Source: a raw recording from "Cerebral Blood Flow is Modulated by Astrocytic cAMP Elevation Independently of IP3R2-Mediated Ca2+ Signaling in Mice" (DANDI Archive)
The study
Astrocytes wrap the brain's blood vessels. The authors ask whether a rise in astrocyte cAMP changes vessel diameter, and whether this needs calcium release through the IP3 receptor IP3R2. Other recordings use a light-activated cyclase (bPAC), IP3R2 knockouts or startle; no light activation is listed here.

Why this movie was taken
It is one of several whisker-stimulation recordings (30 s, 1 min or 2 min), serving as a comparison. A female IP3R2 wild-type mouse, 17 weeks, received 1 min of whisker stimulation; its start time is not stored. Whether she was awake or anaesthetised is not stated. Somatosensory cortex is seen from above by one-photon macroscope (excitation 560 nm, 5 frames/s). Astrocytes carry Pink Flamindo, which brightens as cAMP rises; vessels are dark and single cells are not resolved. Left: fluorescence, fixed contrast. Right: smoothed brightness change from the first 40 s, black -2% to white +2%, mid-grey none, with each pixel's slow trend removed, which may also hide slow real changes. Blood volume, movement and bleaching also alter brightness; motion is uncorrected. The clip runs 0 to 636 s, one frame per 4 s, each averaging 10 of every 20 raw frames. Scale not recorded; not chosen for its content, so it may be uneventful.

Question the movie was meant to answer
Does astrocyte cAMP sensor brightness in the cortex change during a recording with whisker stimulation, and if so when and where?

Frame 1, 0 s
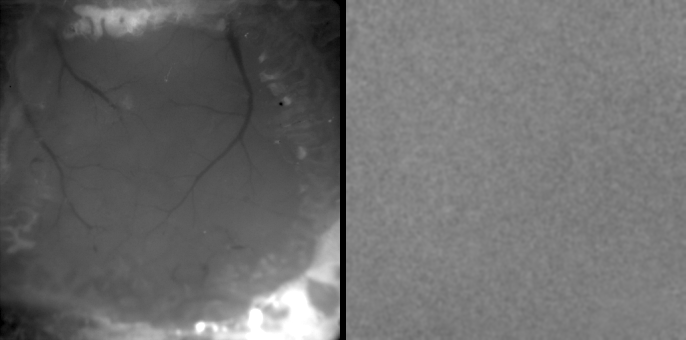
Astrocytes tile this patch of somatosensory cortex, and their endfeet wrap the vessels that branch across and dive into it. The vessels stand out dark because haemoglobin absorbs the light, while the even glow between them is pooled Pink Flamindo fluorescence from many astrocytes plus some background. The much brighter rim is probably bone or tissue at the window's edge, not high cAMP.

Whisker deflection normally excites barrel cortex through the thalamus, and local arterioles dilate within seconds. In other work, noradrenaline released during arousal raises astrocyte cAMP through Gs-coupled receptors and adenylyl cyclase, typically over tens of seconds, and phosphodiesterases then clear it. A barrel-driven response should therefore be local, whereas an arousal-driven one should be broad. This mouse has intact IP3R2, so its astrocytes can also release stored calcium. Extra blood would absorb more light and dim the signal, opposing a cAMP rise.

For now the astrocytes show no cAMP change: the map is near mid-grey throughout, with only fine grain and a very faint side-to-side gradient that follows no vessel or cortical patch. This is expected, since the frame lies within its own 40 s reference, so it gives no absolute cAMP level. Nothing shows that stimulation has begun.

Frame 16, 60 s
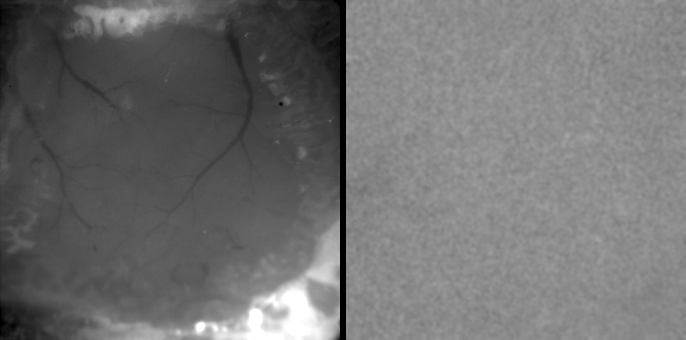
Astrocyte cAMP shows no clear response in the first minute. By 60 s the map is slightly lighter, by roughly a quarter of a percent, after hovering at or just below neutral through 48 s. The lift is only a little larger than the earlier flicker.

Its breadth argues against a barrel-restricted response: no cortical patch stands out, and the lift extends over the bright rim, which is probably not cortex. Astrocytes raising cAMP together during arousal could give a broad signal, but brighter illumination or a small fall in blood absorption would also fit, and a shared rim change favours a non-astrocytic cause. One frame cannot show whether it lasts.

The pial vessels keep their visible calibre. A barely visible lighter streak beside the bend of the large vessel could be slight vessel movement or a change in blood content, rather than endfoot cAMP. Nothing here dates the start of whisker stimulation.

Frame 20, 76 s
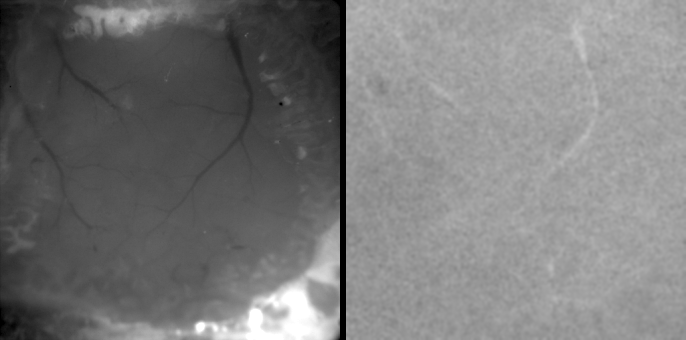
A local blood response appears in the cortex just before the surface vessels change, the best sign so far that whisker input has arrived. At 64 s a diffuse patch beside the outermost vessel tree, near the window's edge, drops about 0.2% below the rest of the field and slightly below its own reference; by 72 s it is about 0.3% below. Activated barrel cortex filling with blood would absorb more light in this way, whereas a cAMP rise would brighten the sensor.

Between 64 and 68 s several separate surface vessels lighten together, the large curved vessel by 0.2-0.3% more than its surroundings. By 76 s the trees on the dimmed side have lost about half of this, while the curved vessel stays lighter. Less absorption by blood is likely: washout of deoxyhaemoglobin if these are veins, or a fall in their blood volume. In awake mice, large draining veins lose haemoglobin early in locomotion, before the whisker region gains it (PMC11931294), so movement or arousal could contribute. Visible calibre changes by no more than a few percent, and vessel displacement is negligible.

The earlier broad lift fell back at 64 s. A new one reaches roughly half a percent by 76 s, and the rim shares it, so pooled astrocyte cAMP is only one candidate. Stimulation has probably begun, at about 60-68 s.

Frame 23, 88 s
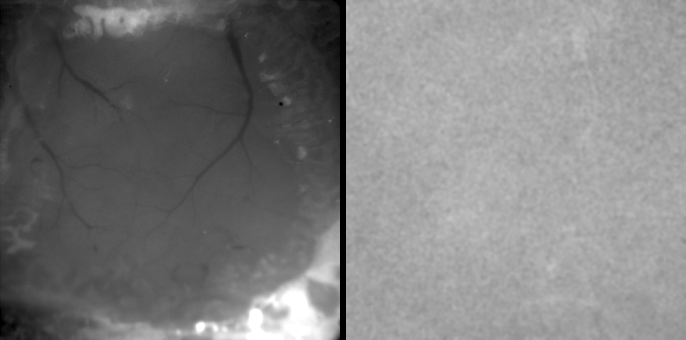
The vascular response weakens without ending, while the slower tissue signal keeps building. The large curved vessel is still 0.2-0.3% lighter than its surroundings at 80 s; by 88 s its bend and lower course have nearly blended in, but its upper trunk keeps about half of its peak contrast. The dimmed patch near the outermost vessel tree also shrinks, from about 0.14% below the field at 80 s to almost nothing at 88 s. Blood there may be returning toward its earlier level, or a brightening process may be cancelling the extra absorption.

Between the vessels, brightness climbs from about 0.55% to nearly 0.7%. A compact paler area emerges between the lower ends of the vessel trees, medial to the dimmed patch, and by 88 s stands about 0.16% above the rest of the field. It is local enough to be a cortical response, though it lies outside the patch that dimmed first. Astrocytes accumulating cAMP there would fit, and so would a local fall in blood volume beside the activated zone.

The broad component is compatible with noradrenaline-driven cAMP, which peaked about 42 s after a foot shock in other work (PMC6981284). However, the rim is lighter too, so blood, scattered light or illumination drift could still contribute.

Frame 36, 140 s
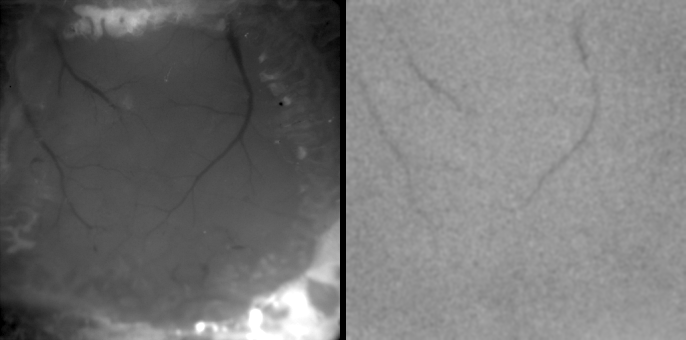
The tissue signal peaks and recedes while the surface vessels swing from lighter to darker than their surroundings. Brightness between vessels tops out near 0.8-0.9% at 96-104 s, holds around 0.6-0.8% to 128 s, then falls to about 0.35% by 140 s. The compact paler area keeps its 0.15% lead over the field until about 128 s and has lost more than half of it by 140 s. A local response lasting some 40 s suits astrocyte cAMP being made and then cleared by phosphodiesterases, but a local fall in blood volume would look the same.

The large curved vessel and its neighbour lighten again at 92-96 s before losing contrast by about 104 s, so the vessel response has two crests. Fine distal segments then look slightly darker than the tissue. Those near the pale area still carry most of the general brightening, so their contrast may mean only that the tissue around them brightened more. The main trunks change more decisively at 128-140 s, falling faster than the tissue until the top of the curved vessel is back at its own reference level.

If stimulation began near 64 s, this trunk change comes close to its end. Loss of the extra flow, with deoxyhaemoglobin returning if these are veins, is therefore a good explanation; refilling of previously narrowed vessels is another.

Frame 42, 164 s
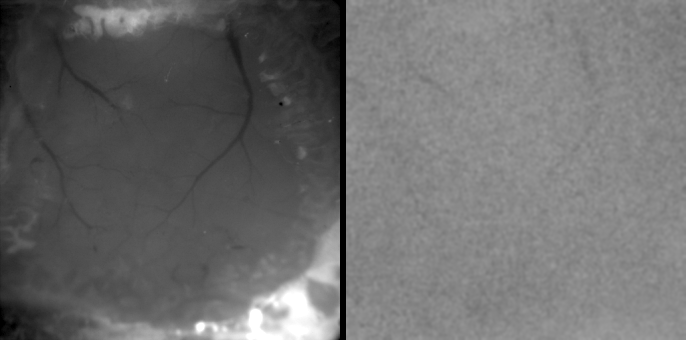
The surface circulation recovers quickly while the tissue signal keeps falling slowly, again pointing to two processes. The main trunks stay darker than their surroundings through 148 s, then mostly fade by 152 s, leaving faint traces on the large curved vessel and its neighbour that persist to 164 s. A change within about 4 s suits blood flow, oxygenation or volume resetting; endfoot cAMP would probably clear more slowly. If stimulation began near 64 s, this comes well over 20 s after it ended, so it does not mark stimulus offset.

Between the vessels, brightness holds near 0.4% until about 148-152 s, then eases to roughly 0.2% by 164 s. Because it falls as the vessels absorb less, surface-vessel blood alone does not explain it. Phosphodiesterases clearing astrocyte cAMP would fit, but capillary blood volume or illumination drift remain possible, since the decline is broad, includes the rim and outlines no barrel.

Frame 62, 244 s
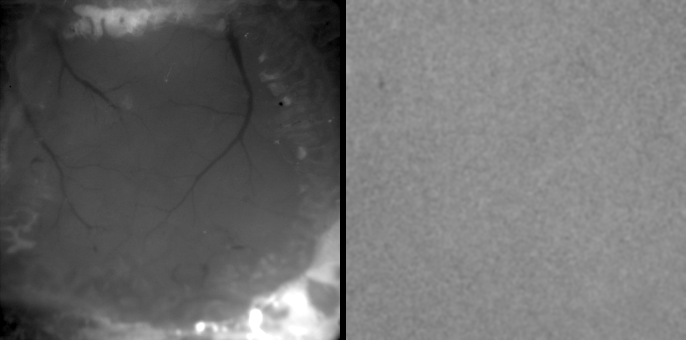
The cortex settles into a quiet phase, with the surface circulation back near its reference state and no new astrocyte cAMP rise. The last faint dark traces on the large curved vessel and its neighbour are still present at 176 s but essentially gone by 192 s. Their blood content or oxygenation has therefore probably returned to its starting balance, without another swing as large as those before 150 s.

Between the vessels, the signal stops falling and stays roughly 0.2-0.3% above the reference, with a slight lift around 204-216 s no larger than earlier flicker. This corrects my impression of a continuing decline at 164 s. A plateau would fit phosphodiesterases having cleared most of an earlier cAMP rise, with synthesis and breakdown now balanced. The remaining offset does not prove raised cAMP, because trend removal or illumination could leave one this small. No barrel-shaped patch appears, so nothing here indicates a delayed local response to whisker input.

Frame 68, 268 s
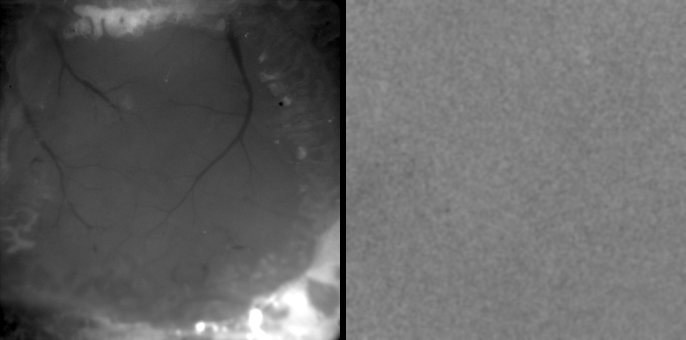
The plateau breaks: after a slight broad lift to perhaps 0.4% at 248-252 s, the tissue signal falls steadily and reaches roughly the reference by 268 s. The residual offset I described at 244 s was therefore not a settled balance, and this drop over about 16 s is probably too quick to be slow-trend removal alone.

Phosphodiesterases clearing a small remaining astrocyte cAMP pool could produce the fall. So could capillaries filling with blood, or dimmer illumination, and the last gains weight because the rim falls too. By 268 s the side that lagged at 76 s looks marginally darker, but no barrel is outlined.

The large curved vessel is faintly lighter than its surroundings at 256-260 s, then blends in again by 264-268 s. Its blood may briefly have absorbed slightly less as the tissue dimmed, perhaps a weak spontaneous flow fluctuation, but the streak is too faint to separate from slight movement. The circulation shows no swing like those before 150 s.

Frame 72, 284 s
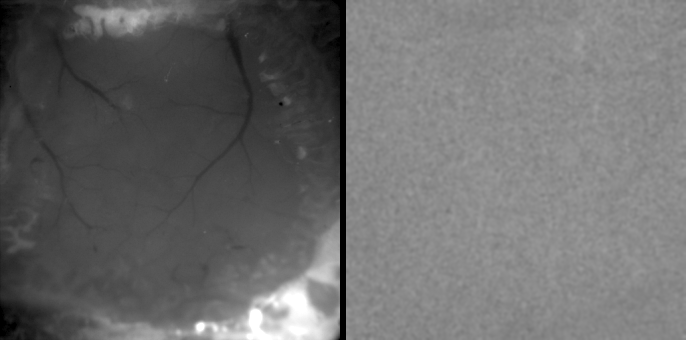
The tissue signal recovers, so the fall at 268 s now looks more like a brief dip than the last stage of cAMP clearance. Brightness between the vessels wavers near the reference until 276 s, then edges up to roughly 0.15-0.2% by 280-284 s, close to where it sat during much of the earlier quiet phase. That weakens my suggestion that phosphodiesterases were removing a leftover astrocyte cAMP pool, since a completed clearance should not reverse so soon. A slow spontaneous fluctuation in capillary blood volume, or illumination drift, would fit a small fall and return better, although a weak new cAMP rise is possible. The lift is broad and outlines no barrel.

The upper trunk of the large curved vessel stays faintly lighter than its surroundings from 272 to 284 s, by 0.10-0.17%, about half the contrast it reached near 72 s. A slight, sustained change in its blood absorption could cause this. The other vessel trees scarcely take part, so it is not a repeat of the coordinated response.

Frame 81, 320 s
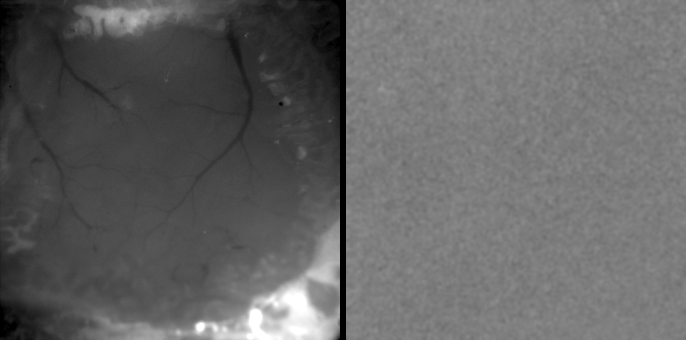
The broad tissue signal slips back to about the reference level, while the surface circulation stays quiet. Brightness between the vessels holds near 0.2-0.3% to about 296 s, then eases through 304-312 s and is close to neutral at 320 s. The recovery I described at 284 s therefore lasted only tens of seconds.

With the earlier dip near 268 s, this makes a slow wander around a small offset more likely than a single cAMP pool being cleared by phosphodiesterases. Slow spontaneous changes in capillary blood volume could do this, and so could illumination drift, since the fall again includes the rim. A small fluctuation in pooled astrocyte cAMP cannot be excluded.

The faint light trace on the large curved vessel's trunk persists at 288 s but is gone by 296 s, before most of the tissue fall, and no vessel tree darkens. A large change in surface-vessel blood therefore does not accompany the decline. No barrel-shaped patch emerges.

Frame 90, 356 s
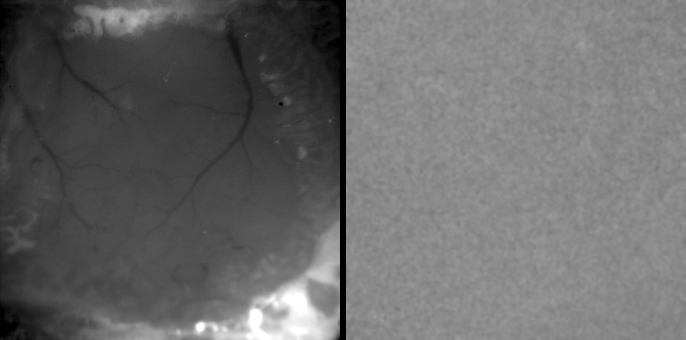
The tissue signal edges up again with no accompanying swing in the surface vessels, so the cortex is probably still in the slow wander I described at 320 s. Brightness between the vessels stays at the reference through 340 s, then lifts to about 0.1% at 344-352 s and nearly 0.2% at 356 s.

This lift is only about a fifth of the peak near 100 s and lacks the abrupt lightening of whole vessel trees that opened that episode, so nothing here suggests a second arousal-like or sensory event. Slightly lower capillary blood volume, or brighter illumination, would fit, the latter because the rim lightens too. A weak, shared rise in astrocyte cAMP is possible, but its size is within the range of the other slow fluctuations. The upper trunk of the large curved vessel is at most 0.1% lighter than its surroundings at 348-356 s, barely above its usual scatter. No barrel-shaped patch appears, so the astrocytes show no local response.

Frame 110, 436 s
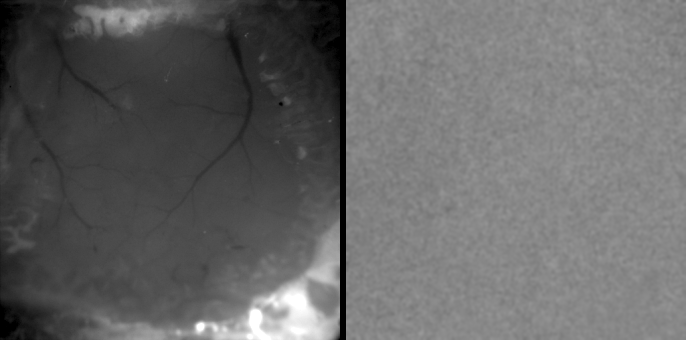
The cortex stays in its slow wander: the lift at 356 s does not grow into a second episode. Brightness between the vessels is about 0.2% from 360 to 376 s, dips to less than 0.1% at 380-384 s, returns to 0.2-0.3% at 396-400 s, and then sits around 0-0.2% from 408 to 436 s. This up-and-down pattern, barely larger than earlier flicker, does not look like astrocytes building up cAMP and phosphodiesterases then clearing it. Small capillary blood-volume fluctuations or unsteady illumination are more likely, although a weak cAMP change could be hidden among them.

The upper trunk of the large curved vessel is faintly lighter at 380 s and again at 392-396 s, by about 0.15-0.17%, and fades by 404-408 s. Being mostly confined to one segment, it probably reflects a local change in blood absorption; other vessel trees hardly join in, unlike at 68-76 s. The astrocytes still show no barrel-shaped response.

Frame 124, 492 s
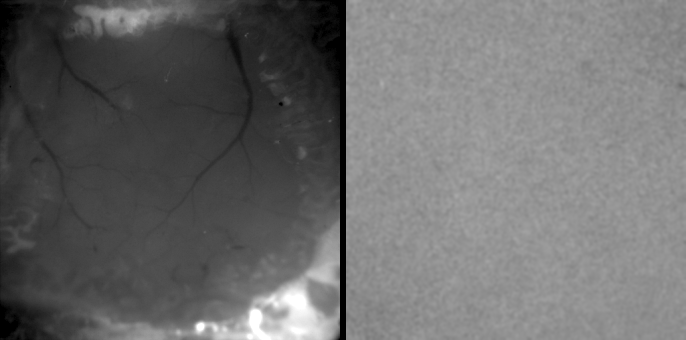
The cortex stays quiet for most of this interval, then the broad tissue signal lifts at its end without a matching surface-vessel response. Brightness between the vessels wavers around 0.1-0.2% through 484 s, and by 492 s it is roughly 0.3%, somewhat above the lift at 356 s and less than half the peak near 100 s.

The added 0.1-0.2% within about 8 s is small enough to be another step in the slow wander, and it reaches the rim as well. Brighter illumination or a small fall in capillary blood volume is therefore more likely than astrocytes building up cAMP, although the start of a shared cAMP rise cannot be ruled out from one frame.

The upper trunk of the large curved vessel carries only a faint darker spot at 492 s, probably local blood absorption. No vessel tree lightens as at 64-68 s, so this does not look like a repeat of that episode, and no barrel-shaped patch of astrocytes stands out.

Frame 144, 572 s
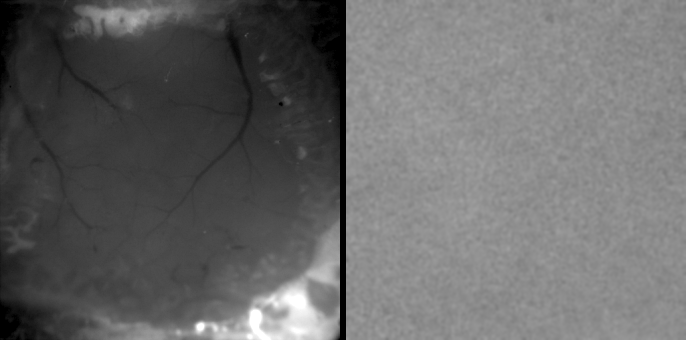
The cortex stays in its slow wander, and the lift at 492 s did not start a second cAMP episode. Brightness between the vessels eases to perhaps 0.1-0.2% by 520 s, climbs again to about 0.4% at 544 s, then falls back to roughly 0.2% by 572 s. Each swing takes some 20-30 s, a pace that would allow astrocytes to make cAMP and phosphodiesterases to clear it. However, the peak is only about half that near 100 s and the rim shares the change, so unsteady illumination or small fluctuations in capillary blood volume remain more likely.

The surface vessels stay indistinguishable from the tissue around them through the whole rise and fall, without the coordinated lightening and later darkening seen before 150 s. Their blood content and oxygenation therefore probably changed little. No barrel-shaped patch of astrocytes appears, so this late period still gives no sign of a delayed local response to whisker input.

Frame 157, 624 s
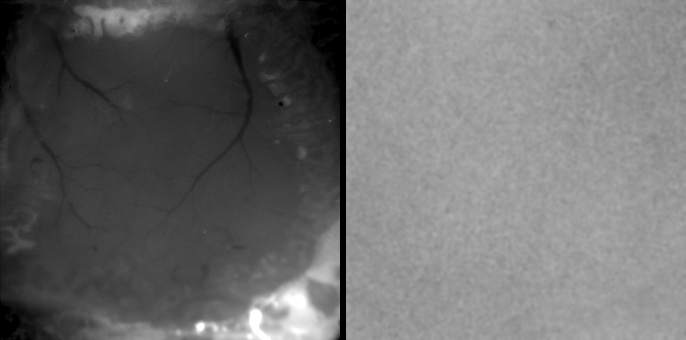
The cortex ends the interval on another slow, broad climb, still without a surface-vessel response. Brightness between the vessels eases to about 0.2% at 580 s, holds near 0.3% from 588 to 616 s, then rises to 0.4-0.5% by 624 s, about the size of the 540-544 s peak and roughly half that near 100 s.

A build-up over some 40 s is slow enough for astrocytes accumulating cAMP, but the rim lightens just as much. Falling capillary blood volume, illumination drift or imperfect trend removal near the recording's end could also produce it, and too little time remains to see whether it is cleared.

The vessels still blend with the tissue, so their blood content probably changed little, and no barrel-shaped patch appears. The local and vascular changes from 64 to about 150 s therefore remain the only distinct episode. Its form suits a haemodynamic response to the whiskers, while its broad and focal brightening may include astrocyte cAMP that this recording cannot separate from blood.

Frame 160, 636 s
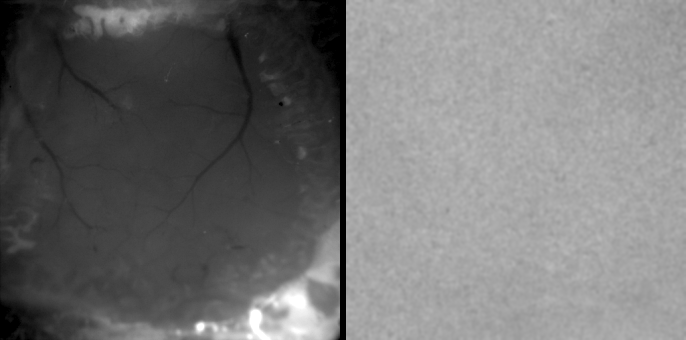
The broad tissue signal keeps edging up to the end of the recording, with no surface-vessel response. Brightness between the vessels wavers at 628-632 s, with the side nearest the large curved vessel gaining first at 628 s and losing that lead by 632 s. At 636 s it reaches 0.6-0.65%, the highest since the early episode and about three-quarters of its peak.

Size alone therefore separates this lift from the 100 s peak less well than I suggested at 624 s. The clearer differences are that no vessel tree lightens or darkens, no cortical patch dims first, and no compact pale area stands out. Astrocytes slowly accumulating cAMP would fit the pace, but the rim rises almost equally. Illumination drift or trend removal failing near the end is more likely, since most other recordings of this set also climb in their last seconds. The recording stops before any clearance could be seen.

The only local cortical responses remain the brief dimming from 64 s and the paler area that followed it. With no stored stimulus time the link to the whiskers is inferred, though that timing makes it probable.

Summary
Astrocytes tile the cortex and wrap its vessels; Pink Flamindo reports their pooled cAMP, while haemoglobin absorbs some of the same light, so astrocyte and blood signals overlap. The first minute is quiet apart from a small broad lift at 56-60 s. At 64 s a cortical patch beside the outermost vessel tree dims, by 72 s about 0.3% below the field, probably because activated cortex takes on blood. Several surface vessels lighten together at 68 s, fade, and lighten again at 92-96 s. The tissue brightens more slowly and broadly, peaking near 0.8-0.9% at 96-104 s, and a compact paler area lies about 0.15% above the field from 88 to 128 s. From 128 s the main trunks become darker than their surroundings, essentially by returning toward their reference while the tissue is still bright; this mostly ends by 152 s, with traces to about 180 s. The tissue signal then wanders between the reference and about 0.45% until a final climb to 0.6-0.65% at 636 s. No other coordinated vessel swing occurs.

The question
Yes for brightness, but not proven for cAMP. Sensor-channel brightness rises across the field from 68 s, peaks at 96-104 s and falls to less than half by 140 s. Locally, one patch dims at 64-84 s and a neighbouring area is palest at 88-128 s. In all five other whisker recordings examined, vessels or a cortical patch also change at 64-68 s. In three from other mice the dim patch lasted about 30, 60 and 120 s with 30 s, 1 min and 2 min of stimulation, so stimulation probably starts here at about 60-68 s and ends near 128 s. That supports a whisker-evoked blood response. The broad rise could include astrocyte cAMP, but the rim, probably not cortex, brightens nearly as much, blood absorption contributes, and the late climb shows that drift or trend removal can make a signal almost as large. In widefield imaging of plain GFP, blood alone produces apparent fluorescence responses (PMC12119086).

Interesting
1. The dimming and the vessel lightening start within one or two frames of each other and have opposite signs. Barrel cortex gaining blood while surface veins are washed of deoxyhaemoglobin, or lose volume, would explain this. I am confident of the signs, moderately so of the cause. Two-wavelength reflectance, with arteries and veins identified, would test it.

2. The local dimming faded by 84-88 s, before stimulation had probably ended, and a paler area appeared next to it. Astrocyte cAMP rising locally, or blood volume falling around the activated zone, could do this. Confidence is low: the 30 s recording of the same mouse shows only a hint of the paler area. Repeats with a cAMP-insensitive sensor would decide.

3. The trunks turned darker than the tissue near the likely end of stimulation. Loss of extra flow fits; I am fairly confident of the timing and unsure of the cause. Varying stimulus length while tracking each vessel would show whether the change follows stimulus offset.

